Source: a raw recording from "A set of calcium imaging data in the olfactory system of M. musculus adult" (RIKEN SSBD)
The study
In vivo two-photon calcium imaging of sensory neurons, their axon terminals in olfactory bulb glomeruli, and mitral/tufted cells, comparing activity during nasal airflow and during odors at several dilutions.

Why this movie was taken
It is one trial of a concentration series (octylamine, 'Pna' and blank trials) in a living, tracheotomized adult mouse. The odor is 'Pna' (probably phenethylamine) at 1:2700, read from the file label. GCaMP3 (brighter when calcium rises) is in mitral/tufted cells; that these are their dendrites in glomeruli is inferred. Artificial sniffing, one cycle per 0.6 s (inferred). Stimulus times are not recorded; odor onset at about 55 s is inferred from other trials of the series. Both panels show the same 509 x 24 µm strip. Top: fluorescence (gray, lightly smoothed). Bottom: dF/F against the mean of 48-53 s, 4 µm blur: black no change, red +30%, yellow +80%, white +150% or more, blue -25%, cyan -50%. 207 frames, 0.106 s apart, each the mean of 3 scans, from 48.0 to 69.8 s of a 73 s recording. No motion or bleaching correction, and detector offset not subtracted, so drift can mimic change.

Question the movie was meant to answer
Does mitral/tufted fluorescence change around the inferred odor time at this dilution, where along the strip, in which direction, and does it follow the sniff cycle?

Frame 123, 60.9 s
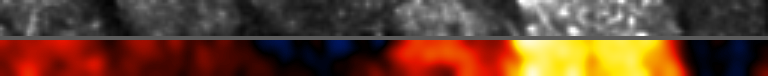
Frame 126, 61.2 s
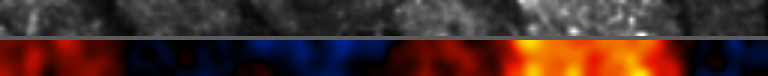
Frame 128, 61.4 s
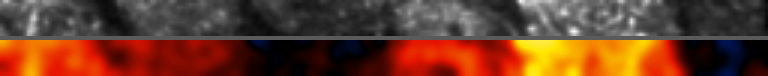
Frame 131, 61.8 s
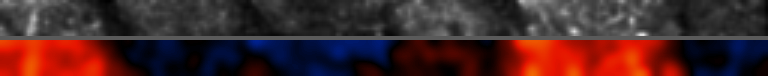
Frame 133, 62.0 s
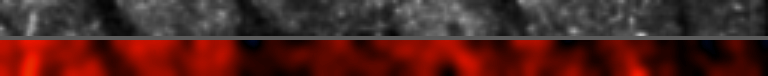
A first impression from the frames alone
The leftmost glomerulus bursts on the same sniff in which the odor-driven glomerulus begins to fail. Seen: the leftmost tuft jumps from about 14% to 48% above baseline between 61.2 and 61.5 s, about twice its earlier sniff peaks. On that sniff the wide tuft reaches only about 63%, against 91% on the one before. The notes record comparable bursts in other odor trials and a later rise of about 10% in the blank. Inference: this may be an odor-off response, from receptor neurons released from odor block, from mitral/tufted cells released from inhibition, or from a low-concentration optimum crossed as odor washes out. A valve-related flow change is the main alternative.

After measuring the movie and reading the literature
One glomerulus brightens when the odor stops
In one mouse, the output-cell dendrites of one olfactory bulb cluster brightened on the first sniff after the inferred end of odor in 4 of 4 odor trials, clearly more than in the single blank trial only for the 3 trials with the odor labelled 'Pna', so an airflow or valve contribution is not excluded.

What could not be tested comes first. Odor duration was fixed, no valve or flow record exists, and sensory axons were not imaged. The one blank trial speaks partly against an odor-only explanation.

The observation itself is sound. One glomerulus of this mitral/tufted strip responds strongly to odor. As its response collapses, the leftmost glomerulus gives its largest sniff of the trial, first of 35. It rises from 0.15 to 0.48 between 61.23 and 61.55 s, against earlier odor peaks of 0.19 on average and 0.24 at most. The step is 6.7 standard deviations above ordinary change. Meanwhile the wide tuft falls from 0.90 to 0.62 and the other four tufts hardly move. Lateral motion, saturation, repeated frames, temporal smoothing and a single bright structure do not explain it. The percentages depend on the detector offset: the gray panel gives about 2.3 times larger values.

It repeats with limits. A step occurs in 4 of 4 odor trials, but a smaller one occurs in 1 of 1 blank (+0.12). Measured above each trial's own ramp, the 3 Pna trials give 0.17 to 0.28, octylamine 0.11 and the blank 0.09. Octylamine is therefore not distinguishable from the blank, and there the wide tuft does not fall on the burst sniff. The firm claim is 3 of 3 Pna trials in one mouse.

The blank is not clean. The left tuft peaks near inferred onset (z 4.8), and the wide tuft and its neighbours respond between about 56 and 62 s. Either trace odor remained or flow changed. A valve transient may contribute to every trial, but as sole cause it fits poorly with Pna: the steps are twice the blank's and odor onset lowers the left tuft in 4 of 4 odor trials, though the dip at 1:8100 is within noise.

The most likely reading, about 60%, is an odor-offset response to Pna, perhaps release from inhibition. That mechanism is inference, and bulb or receptor origin is open. A low-concentration optimum crossed in washout remains possible; 1:8100 gives no larger steady response than 1:2700, but lower doses were not tested.

Offset responses of mitral/tufted glomeruli in mice are already in print, with release from inhibition proposed (PMC13066794), and duration-tested OFF responses are known in juxtaglomerular cells (PMC3578271). The likely source paper could not be read. An apparently equal step across dilutions did not survive a second measure. This is a new example of a known kind.

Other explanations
1. Valve, flow or pressure transient as sole cause: about 18%, and a plausible contributor to all trials. For: blank bumps at both ends (z 4.8 on, 3.5 off), octylamine no larger than blank above its ramp. Against: Pna steps are about twice the blank's; L dips rather than bumps at odor onset; on the burst sniff T2, T3, T4 and R are nearly flat in Pna2700 and Pna8100. In Pna300, T2 does rise on that sniff (+0.13), which release from its own suppression would also give.
2. Low-concentration optimum crossed in washout: about 15%. For: in the blank, if contaminated, L rises before W and T4 and again as they fall. Against: steady L is no higher at 1:8100 (0.205) than at 1:2700 (0.192); lower doses were not tested.
3. Delayed ON response at a fixed latency: under 5%; not formally excluded.
4. Spontaneous burst: under 2%; timing repeats.
5. Motion, focus, display or decoding: about 2%; axial motion not measured.

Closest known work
Nearest: PMC13066794 (passages opened): two-photon imaging of mitral/tufted dendrites in awake mouse glomeruli; OFF responses, ON and OFF anticorrelated, release from local inhibition proposed. Differs: awake, fixed concentrations, persistent OFF activity; here tracheotomized, artificial sniffing, a burst of about one strong sniff at two dilutions, and a glomerulus also excited during odor. What is left as new is only this single-glomerulus, sniff-resolved example across three dilutions.
PMC3578271 (passages opened): juxtaglomerular OFF calcium responses that move with odor duration, the control missing here; different cells.
PMC6397952 (passages opened): mitral/tufted spiking codes sniff-to-sniff concentration change; 46/49 of these responses decrease with downward steps, opposite in sign to L.
PMC8059884 (passages opened): facilitating glutamate input, and suppression mostly present already in the input, which weakens a purely lateral-inhibition account; no offset burst in passages read.
PMC7335155 (opened for offset and rebound, no such account): antagonism in sensory neurons, from its abstract.
PMC11908152 (opened, no offset terms; abstract): non-monotonic glomerular responses, a lead for rival 2.

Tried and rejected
Rejected as causes: lateral motion (13), saturation (7), decoding error (7, 8), a single bright structure (26), repeated frames (32), extra smoothing (31), chance (26, 31), a globally stronger burst sniff in Pna2700 (26; other tufts rise modestly one sniff later, T2 0.20, T3 0.10, R 0.05). Withdrawn from my first draft: an odor-general claim (octylamine does not exceed the blank above its ramp), coincidence with W collapse in every odor (absent in octylamine), and an equal increment over 9-fold dilution (not robust), all a check. Not used: longer L lag during Pna odor (91-116 against 47-71 ms), because frames are 106 ms apart and octylamine does not show it (26). Mouse5_9 could not be opened (9).

